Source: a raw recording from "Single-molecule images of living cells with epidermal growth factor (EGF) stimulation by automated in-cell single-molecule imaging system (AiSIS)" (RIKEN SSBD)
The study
An automated microscope finds, focuses and films serum-starved CHO-K1 (Chinese hamster ovary) cells expressing human EGFR-GFP, while a robot adds EGF or mock solution. One short movie was taken per well, in sequence on one day, from the inner 60 wells of a 96-well plate; 33 are available here.

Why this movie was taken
It is the field from well E7 (inferred from the file name), one of a collection made to image single receptors across many wells. Its treatment (EGF dose or mock) and the time since addition are unknown; no addition is recorded during filming. Grey is EGFR-GFP in the basal plasma membrane, by TIRF with 488 nm light. A spot can be one receptor, a cluster or unresolved neighbours. Single panel, 512 x 512 pixels, 37 µm across; 100 consecutive frames 33 ms apart, 0 to 3.3 s. Scaled to 8 bits (brightest spots may be clipped; brightness not comparable between movies), lightly smoothed, fixed contrast, no time binning or photobleaching correction.

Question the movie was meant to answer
How are EGFR-GFP spots distributed at the basal membrane, and how do their positions, brightness and number behave over 3.3 s?

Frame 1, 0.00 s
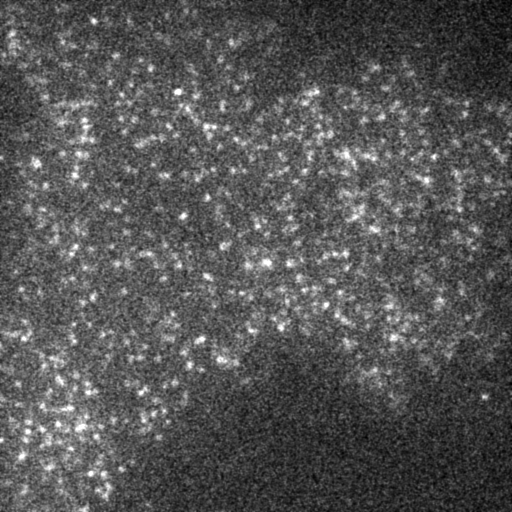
The system is the epidermal growth factor receptor (EGFR) in the glass-facing plasma membrane of CHO-K1 cells, which have little or no EGFR of their own, so the human EGFR-GFP supplies most of the receptor. EGFR crosses the membrane once. From other work, EGF binding favours dimers and larger clusters, the kinase domains phosphorylate partner tails, adaptors such as Grb2 dock there, and receptors slow down and enter clathrin-coated pits. Serum starvation keeps this signalling low beforehand. The next 3.3 s can test how far receptors move, whether spots brighten or dim, and how long they stay visible, but are too short to follow a full response.

At this moment EGFR is spread across the attached membrane as many separate spots over a diffuse haze, probably from fast-moving or out-of-focus receptors. The dark, almost spot-free areas are probably bare glass or membrane lifted beyond the evanescent field, and the curved boundary a cell margin. Spots range from faint to very bright, and some form patches or short rows. The brightest could be clusters, receptors gathered in pits or close neighbours unresolved by the optics. Unstimulated cells also carry some pre-formed clusters, so this snapshot cannot reveal whether EGF is bound.

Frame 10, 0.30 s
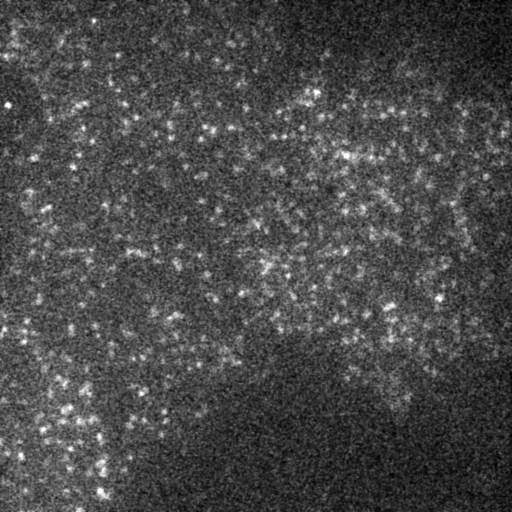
EGFR is reshuffling within the attached membrane while the cell itself holds still: the margins stay in place, yet most individual spots cannot be matched after 0.3 s. Lateral diffusion probably explains much of this. EGFR diffusion measured elsewhere, roughly 0.1-0.3 µm²/s, gives steps near half a micrometre in this time, close enough to the spacing of neighbours to blur identities. A minority stays put, including the bright patch in the dense right-hand region and several spots toward the lower margins, as expected for receptors held in clusters, pits or cytoskeletal corrals.

Bright spots are also fewer and the attached area is slightly dimmer. GFP bleaching or blinking is the likeliest cause, since endocytosis takes tens of seconds. An isolated spot beyond the lower margin remained fixed, then vanished within a frame or so around 0.13 s, consistent with one or a few fluorophores on the glass switching off. None of this reveals whether EGF is bound.

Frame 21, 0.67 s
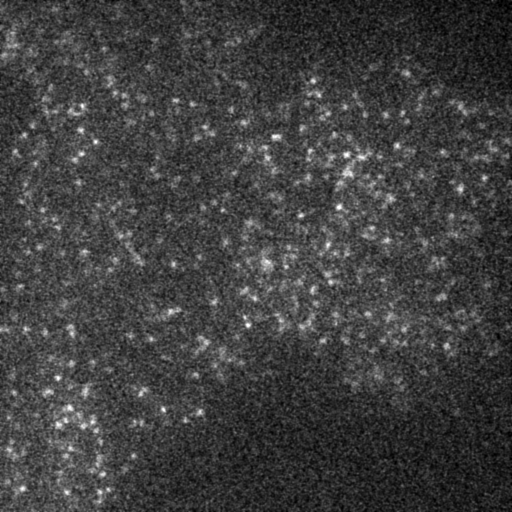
EGFR continues to show two kinds of mobility within a stationary cell footprint. Most spots lose their identity within a few frames through movement, blinking or mixing with neighbours, while a few sites stay occupied. The bright site in the dense right-hand region keeps its position to within about 0.1 µm for the whole interval, yet the spots beside it form a short row, rearrange and partly fade. A broader patch below it also persists while its shape and brightness fluctuate. This suggests a fixed membrane site with changing occupancy, perhaps a clathrin-coated pit, a corral or a close-contact fold, though GFP blinking in a fixed cluster could look similar.

Several spots near the lower-left margin also remain near their starting places, so confinement is not limited to the dense region. Bright spots are somewhat scarcer and the haze slightly weaker, most simply explained by continued bleaching. Without a baseline, these held receptors cannot be attributed to EGF.

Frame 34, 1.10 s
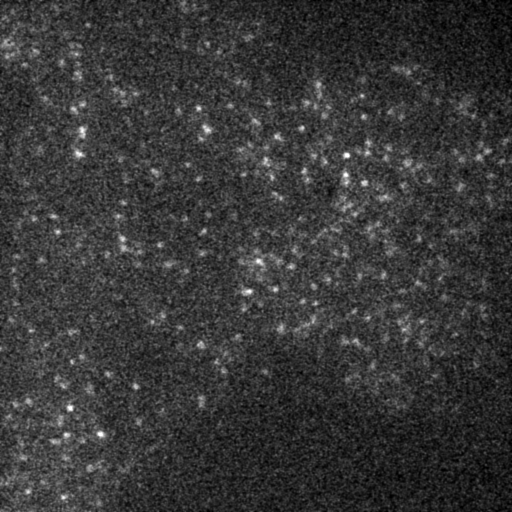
EGFR is still sorting into a mobile majority and a few long-held sites, and the held sites now stand out more because the surrounding population is thinning. The fixed site in the dense region stays within about 0.1 µm for these 0.43 s, when a freely diffusing receptor would typically travel 0.4-0.7 µm. It dims partway through, then ends brighter than before, while neighbouring receptors rearrange beneath it. That recovery against a fading background fits either a receptor arriving at a held cluster or GFP blinking back on.

Similar holding occurs elsewhere: a short column of spots in the left part of the attached membrane, about 1.6 µm apart, and a spot near the lower-left margin keep their places. The broader patch survives, but its brightest point shifts by roughly 0.5 µm, so receptors there are probably exchanging or moving within a larger domain.

The loss of spots is uneven. The strip of membrane along the lower margin, between the lower-left area and the dense region, falls from about 19 spots to 6, while the whole field loses only a quarter. Bleaching with few held receptors there, or slight lifting of this edge out of the evanescent field, could each explain it. Uptake would be too slow.

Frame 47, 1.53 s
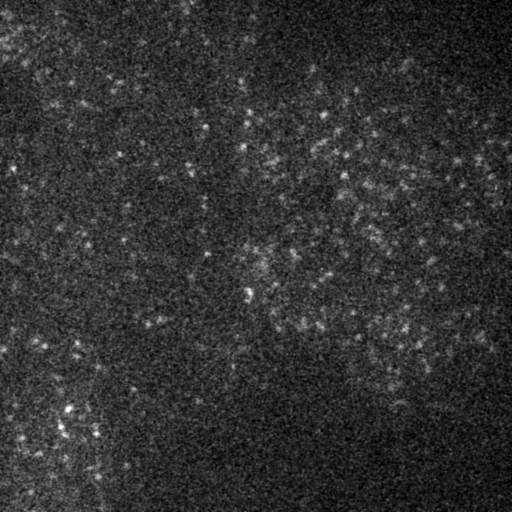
EGFR's held sites are now losing part of their fluorescence, while their positions remain fixed. The long-held site in the dense region stays bright until about 1.33 s, drops to roughly half within 0.1 s, and is still lit in the same place at 1.53 s. A partial drop without drift fits one of a few GFPs at the site switching off, so the site probably held more than one labelled receptor. About 1.5 µm away, a neighbouring spot keeps its place within about 0.2 µm and is the brighter of the two from 1.33 s, so holding is not unique to one site. Two bright spots in the left-hand column also disappear between 1.23 and 1.33 s. Such quick losses most simply reflect GFP bleaching or blinking, although release of a receptor is possible; uptake would be much slower.

The broader patch loses its bright point but keeps its haze, and a spot at its lower edge fades and then reappears almost in place, which fits either a new arrival or GFP recovery. One lower-left spot stays bright and fixed throughout. Elsewhere receptors keep rearranging, with no sign of net clustering.

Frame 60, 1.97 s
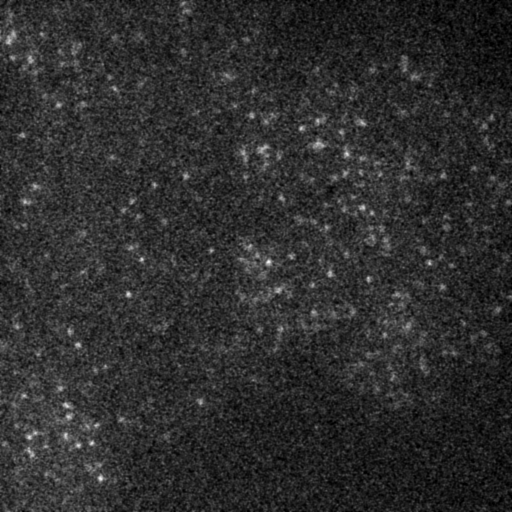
EGFR's held sites are regaining signal in places, so the losses around 1.3 s did not begin a general shutdown. The dense-region site that halved then, and its neighbour 1.5 µm away, remain dim but lit in the same places up to 1.97 s, so something is still holding receptors there. In the upper dense region, an elongated patch tightens into one bright spot by 1.70 s, then broadens and dims while its centre stays within about 0.2 µm. The broader patch below fluctuates in the same way: its lower-edge spot is gone by 1.70 s, and several separate spots resolve inside it by 1.83 s. One of these becomes the brightest by 1.90 s, nearly 2 µm from the earlier peak. Both were visible at 1.83 s, so the peak switched sites rather than travelling.

Receptors probably pass in and out of membrane domains that outlast any one occupant, such as corrals, pits or folds, though GFP recovery from a dark state would look alike. The bright lower-left spot dims near its place, and most other spots still lose their identity. Bright spots do not accumulate overall, and EGF's role remains undetermined.

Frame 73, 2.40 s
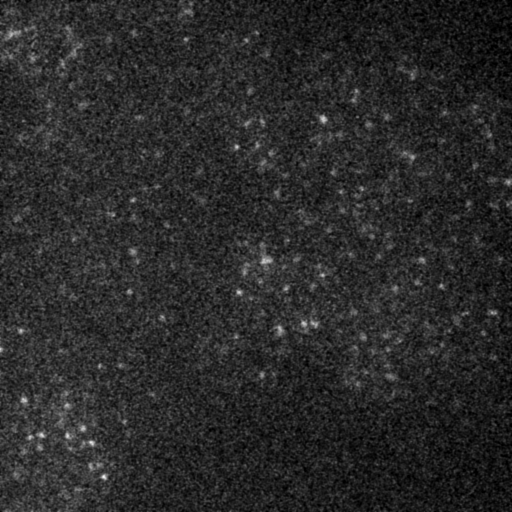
EGFR's longest-watched site now empties. The dense-region site that has been lit in one place for about 2 s shifts by roughly 0.3 µm at 2.03-2.07 s and is gone by 2.10 s, and another fixed spot in the upper dense region goes out by 2.17 s. The first could be a receptor leaving its trap or a passing neighbour as the last GFP bleaches; the second fades without drifting, as bleaching or blinking would predict.

The broader patch behaves differently. Its brightest spot is lost between 2.00 and 2.03 s, as a spot about 1.7 µm away becomes the brighter; that one was already lit in its own place, so no receptor needs to have crossed between them. By 2.27 s a bright spot is back within about 0.5 µm of the original site, and it stays there to 2.40 s. Receptor exchange or GFP recovering from a dark state could each explain this.

Holding continues elsewhere. A spot in the upper dense region flickers yet stays within roughly 0.3 µm, while one at the far side of the dense region and one in the lower-left area keep their places within about 0.1 µm. Bright spots in the dense region keep thinning, as bleaching would predict. EGF's role remains unresolved.

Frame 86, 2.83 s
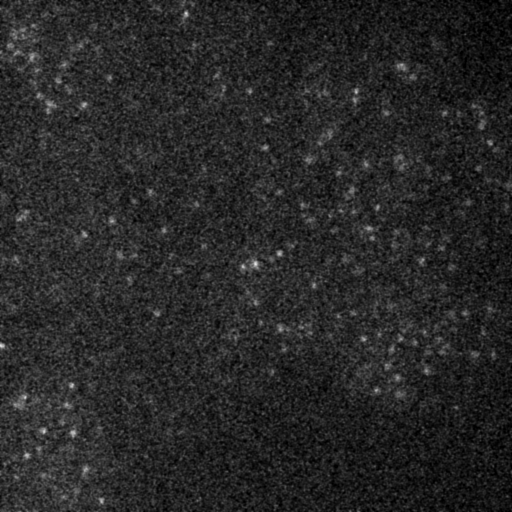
EGFR continues to light the same domains intermittently, and the broader patch now shows two neighbouring sites being relit. Two bright spots about 1.3 µm apart at 2.53 s give way to an elongated smear some 2.5 µm long at 2.60 s, then to faint spots. By 2.77 s one site is bright again, and by 2.83 s a pair lies within about 0.1 and 0.3 µm of the original positions. The smear is too long for one receptor at typical EGFR speeds in a single exposure, so it is probably several dim receptors overlapping, perhaps along a fold or barrier. Exchange or GFP blinking could account for the return.

Other receptors are held only briefly. Two left-hand spots stay in place until 2.60 s, then are lost by 2.73 s. A spot in the upper dense region holds within about 0.3 µm from 2.60 to 2.77 s before fading into a streak, perhaps escape along a fold or several overlapping receptors. The lower-left area loses some of its brightest spots while others remain, and the margin below the dense region holds. This is turnover of visible receptors without net clustering, and it does not distinguish EGF from mock.

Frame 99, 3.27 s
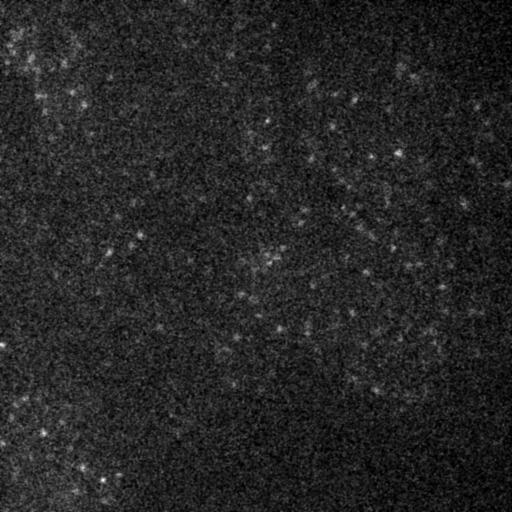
EGFR ends the movie with the same mix of mobility as it began: held receptors among a shifting majority. One spot in the lower dense region stays within about 0.1 µm for the whole 0.43 s, weak near 3.00 s and brightest at 3.07 s, so its fluorescence varies while its position does not. Two spots 2 µm apart in the upper dense region also keep their places, although one blinks out briefly near 3.20 s, as does one in the lower-left area without blinking. A left-hand trio visible by 3.07 s persists to the end, although one member drifts roughly 0.7 µm.

The broader patch loses its paired bright spots by 2.97 s, then relights about 1 µm away by 3.17 s. From this patch, receptors repeatedly fall along much the same 2.5 µm diagonal, as separate spots at 2.83-2.93 s, a faint streak at 3.10 s and spots again at 3.17 s. Its recurrence makes a membrane fold or cytoskeletal barrier more likely than a single chance alignment, and one receptor could hardly diffuse that far in one exposure.

Bright spots thin slightly further across the field, probably through bleaching. The far left membrane beside the small dark notch is an exception, keeping about 15 spots. Net clustering is not evident, and EGF's role remains unresolved.

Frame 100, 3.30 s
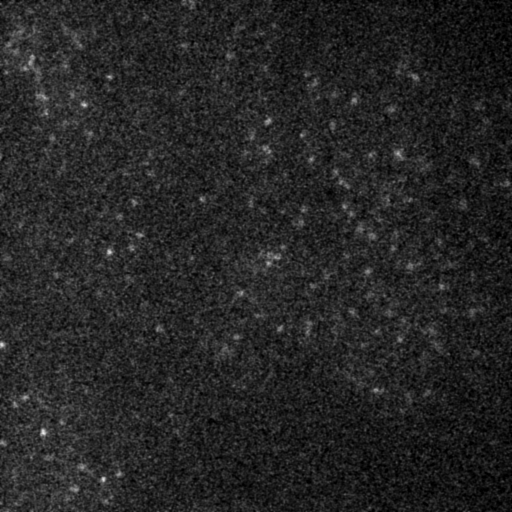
EGFR barely moves in this last 33 ms, so most of the brighter spots can be matched between the two frames. The left-hand trio, the bright spot in the upper dense region and several lower-left spots keep their places within roughly 0.2 µm. Typical EGFR diffusion would give a step of only about 0.1-0.2 µm in this time, so one frame cannot separate held receptors from slowly moving ones. It does support the earlier view that identities are lost over several frames, as small steps, blinking and crowding add up.

Brightness varies more than position: one trio member dims while a faint spot between the trio and the dense region brightens in place. This is within frame-to-frame flicker, from GFP photophysics, noise or small movements, so it need not mean binding or release. The margins hold and no net clustering appears, leaving EGF's role undetermined.

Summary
EGFR is a single-pass receptor that diffuses in the plasma membrane. From other work, EGF promotes dimers and clusters, adaptor docking, slowing and uptake. At 0.00 s, EGFR-GFP lay across the attached CHO-K1 membrane as many spots over a haze. Within 0.30 s most spots had lost their identity, as expected from diffusion, blinking and crowding, while a minority stayed put. One site in the dense region held within about 0.1 µm for 2 s: it dropped to half brightness at 1.33-1.40 s without drifting, then went out by 2.10 s, as if a few GFPs switched off one after another. From 1.7 to 2.8 s, receptors or recovering GFP relit sites within a broader patch, including a pair about 1.3 µm apart at 2.53 and 2.83 s. Held spots remained among a shifting majority at 3.27-3.30 s. Spots and haze thinned while the margin below the dense region held, mostly through bleaching, since uptake takes tens of seconds. The loss was uneven between membrane regions. No net clustering was seen.

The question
The movie answers this partly. Distribution is clear: EGFR occupies the attached membrane unevenly, with dense regions, patches and short rows (0.00 and 0.67 s). Spots above a fixed brightness fall about fivefold from 0.00 to 3.30 s, and signal over the bare area falls to about a third in the dense region, but bleaching is uncorrected. Positions cover a range: most spots cannot be followed beyond a few frames, those followed for a third of a second or longer spread at about 0.1 µm²/s, and some hold within 0.1 µm for 1-3 s. That rate matches 0.11 µm²/s reported for EGFR-eGFP in resting CHO cells (PMC6650801), but larger steps in the crowd are missed, and it cannot show whether this well had EGF. Brightness flickers and drops within 0.1-0.2 s (1.33-1.40 s), but spot size in molecules was not measured. Without treatment or a baseline, nothing here can be assigned to EGF.

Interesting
1. Some receptors are held for the whole movie. A spot near the lower edge of the dense region is lit in nearly every frame, within about 0.1 µm of one place in most of them, while its brightness varies two- to threefold. Elsewhere, immobile EGFR states last about 1 s on average, and the immobile receptors gather in clathrin-coated pits, even without ligand (PMC4648588). A pit exchanging receptors, or one cluster blinking, could hold signal for longer. The holding is fairly certain; its cause is not. Test with a clathrin marker and a bleach-resistant dye on EGFR.

2. EGFR sometimes lines up: a row in the dense region at 0.53 s, and a 2.5 µm diagonal that recurs from 2.83 to 3.17 s. Receptors may follow folds or cytoskeletal barriers, but chance alignment is possible. My confidence is low to moderate. Test by imaging actin and a membrane dye together, then disrupting actin.

3. EGFR spots are lost unevenly. The strip along the lower margin beside the lower-left area goes from about 26 spots at 0.30 s to 6 at 1.10 s and almost none by 2.8 s. The dense region keeps about 30%, and the far left membrane beside the small notch keeps about 70%, with no further fall after 1.7 s. Uneven laser light, differing supplies of fresh receptors, or membrane lifting and settling near the glass could cause this. The difference is measured; its cause is uncertain. Test by tracking membrane height with a membrane dye while varying laser power.

